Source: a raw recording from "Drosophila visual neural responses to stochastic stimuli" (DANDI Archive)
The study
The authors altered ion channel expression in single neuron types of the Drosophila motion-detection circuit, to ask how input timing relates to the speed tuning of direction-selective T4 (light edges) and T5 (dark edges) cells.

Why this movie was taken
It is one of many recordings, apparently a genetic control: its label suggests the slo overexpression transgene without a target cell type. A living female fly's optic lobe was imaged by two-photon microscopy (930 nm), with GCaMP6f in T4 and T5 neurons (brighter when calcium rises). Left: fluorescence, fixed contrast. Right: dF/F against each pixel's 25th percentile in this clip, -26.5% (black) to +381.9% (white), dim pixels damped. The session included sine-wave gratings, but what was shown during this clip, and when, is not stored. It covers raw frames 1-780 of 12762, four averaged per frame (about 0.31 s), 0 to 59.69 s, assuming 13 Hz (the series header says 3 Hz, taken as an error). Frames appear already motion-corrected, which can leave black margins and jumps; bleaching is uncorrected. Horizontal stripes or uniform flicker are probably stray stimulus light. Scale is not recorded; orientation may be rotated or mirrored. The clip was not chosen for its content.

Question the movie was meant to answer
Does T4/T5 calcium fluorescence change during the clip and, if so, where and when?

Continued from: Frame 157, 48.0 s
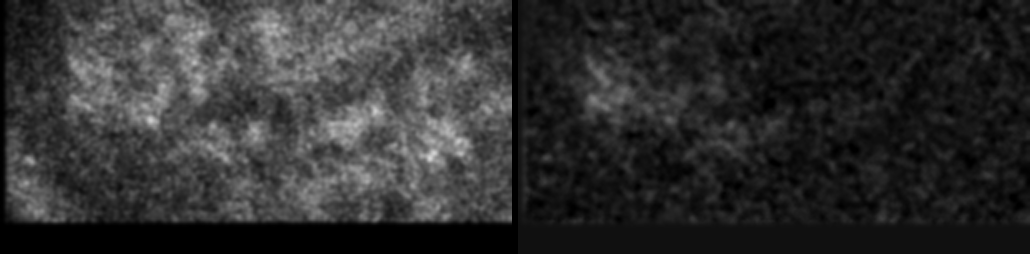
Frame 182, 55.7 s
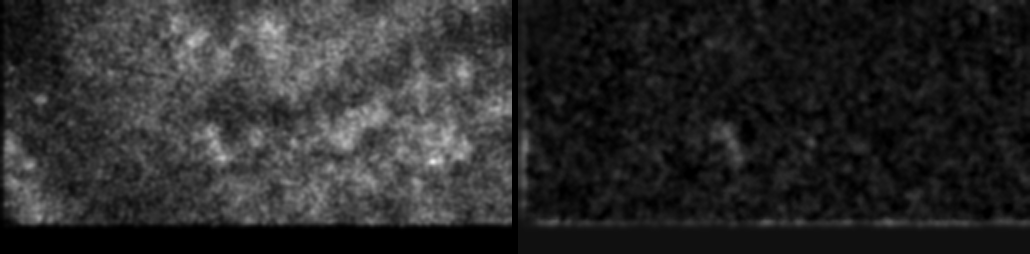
The T4/T5 population finishes its fourth bout and returns to rest, where it stays for most of this interval. The haze near the dim margin is almost gone at 49.2 s and indistinguishable from background by 50.5 s, so its cells have cleared their calcium. Fluorescence falls at the same time in label-poor tissue and by a similar amount across the field, which calcium explains poorly. It probably reflects stray light fading as the screen darkens, as it did around the second bout. A dark edge, and hence T5 cells, is therefore a likely driver of the sweep that has just ended.

Weak activity then returns in isolated spots. A faint patch at 53.2 s is absent at 54.5 s and barely exceeds noise. At 55.7 s a short, paired structure farther inward rises within a single frame, and its fluorescence brightens too, so it is probably one or a few processes with raised calcium, although a slight focus change could contribute.

Scattered weak responses also preceded the first and third strong sweeps by one to three seconds, but no sweep is visible yet. If the roughly 12 s spacing holds, the next should begin near 58 s.

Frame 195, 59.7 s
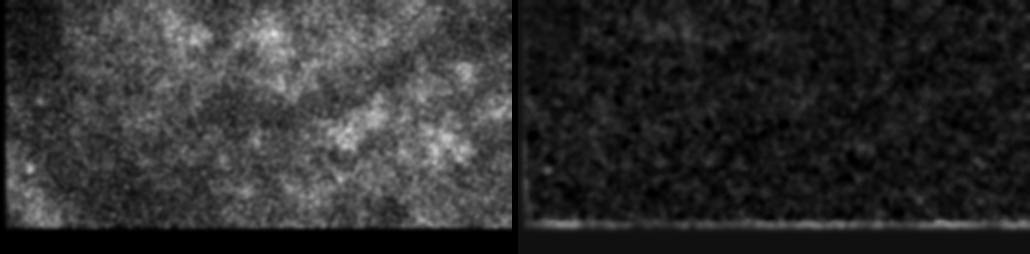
The T4/T5 population produces one more bout, with one strong spot but no strong sweep, and ends the clip close to rest. The paired structure fades by 56.3 s as a compact spot farther inward, first seen at 56.0 s, raises its calcium to nearly 300% dF/F and holds it until 56.9 s. At 56.9-57.2 s fluorescence then rises weakly across most of the field, more where label is dense; an elongated group and a small punctum across the dim strip join, and the paired structure returns. By 57.8 s the spot has cleared, leaving a broad, faint rise in the band across the strip, which dwindles through 59.1 s.

The widespread rise comes about 24.5 s after the one near 32.5 s, which itself came about 24.5 s after the first. That regularity supports a repeated stimulus step, although tissue movement at this moment may add to the weak changes. No ordered handover shows an edge crossing.

The strong sweep expected near 58 s did not appear. The edge may have moved in a direction these cells do not prefer, or reached their receptive fields after the clip ends, since earlier widespread rises led the sweeps by two to three seconds. Calcium does change in local, recurring bouts; a stimulus is the likely cause, but none is recorded.

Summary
T4 and T5 cells detect moving light and dark edges by comparing differently timed inputs from neighbouring points in space; depolarization raises calcium, which GCaMP6f reports. Here the population alternated between rest and local bouts. A few puncta faded by about 1 s, and quiet followed until about 8 s, when fluorescence rose weakly across the field. Scattered activity then led to a strong sweep inward from the dim margin at 11.4-12.6 s, with rest by 13.5 s. A second sweep took nearly the same inward path at 23.7-24.9 s and cleared by 27.1 s. Another field-wide rise at 32.6 s preceded a third sweep, which ran the opposite way, toward the margin, at 34.5-36.0 s; a brief weak string followed near the margin at 36.9 s. A fourth sweep used much of the third's strip in the same direction at 46.8-48.0 s. At 56.0-59.1 s a strong compact spot and a third field-wide rise occurred without a sweep. In the four sweeps, neighbouring processes were recruited in turn as earlier ones cleared calcium, consistent with edges crossing adjacent receptive fields. Large baseline patches persisted, so tissue movement alone is an unlikely cause.

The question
Yes: T4/T5 calcium fluorescence changes in brief, local bouts. The strongest rises come at 11.4-12.6, 23.7-24.6, 34.5-36.0 and 46.8-47.7 s, some reaching the dF/F display ceiling; weaker activity occurs at 0, 8-11, 19-20, 32-34 and 36.9 s, and one strong spot with weak surroundings at 56-58 s. Frames at 34.8 and 46.8 s show strong local responses, while 13.8 and 59.7 s show rest or nearly so. A near-uniform background also rises during the first and third bouts and falls during the second and fourth; because it is the same in label-poor tissue, it is probably stray screen light, not calcium. Another fly of the series shows the same background course, and other flies are active at about the same times, so a shared stimulus schedule is likely. The movie answers whether, where and when clearly for strong events and only partly for faint ones, because of noise and tissue shifts. It does not record the stimulus, identify layers or cell types, or test whether Slo matters.

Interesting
1. The first two sweeps run inward and the last two toward the margin, along two neighbouring paths that overlap little. Adjacent lobula plate layers that prefer opposite motion could explain this; each layer has one preferred direction in other work (PMC5582866). The reversal is well supported, the layers are a guess. Edges in four directions with layer markers would test it.

2. Background light rises with sweeps one and three and falls with two and four, as if light and dark edges alternated. In another laboratory, T4/T5 recordings begin with light and dark edges in four directions, used to identify the cells (PMC13211874). A labelled band at the tissue margin, possibly T4 dendrites, responds strongly only in the first and third sweeps. Sweeps one and three may thus be mainly T4, two and four mainly T5. Confidence is moderate; a stimulus log, or separate T4 and T5 labelling, would settle it.

3. Weak field-wide rises at about 8, 32.5 and 57 s are spaced about 24.5 s apart and precede the first and third sweeps by two to three seconds. They may be weak responses of many cells to a stimulus step, with some tissue movement added. The timing is firm, the cause is not. Imaging a second, calcium-insensitive label would separate calcium from movement.

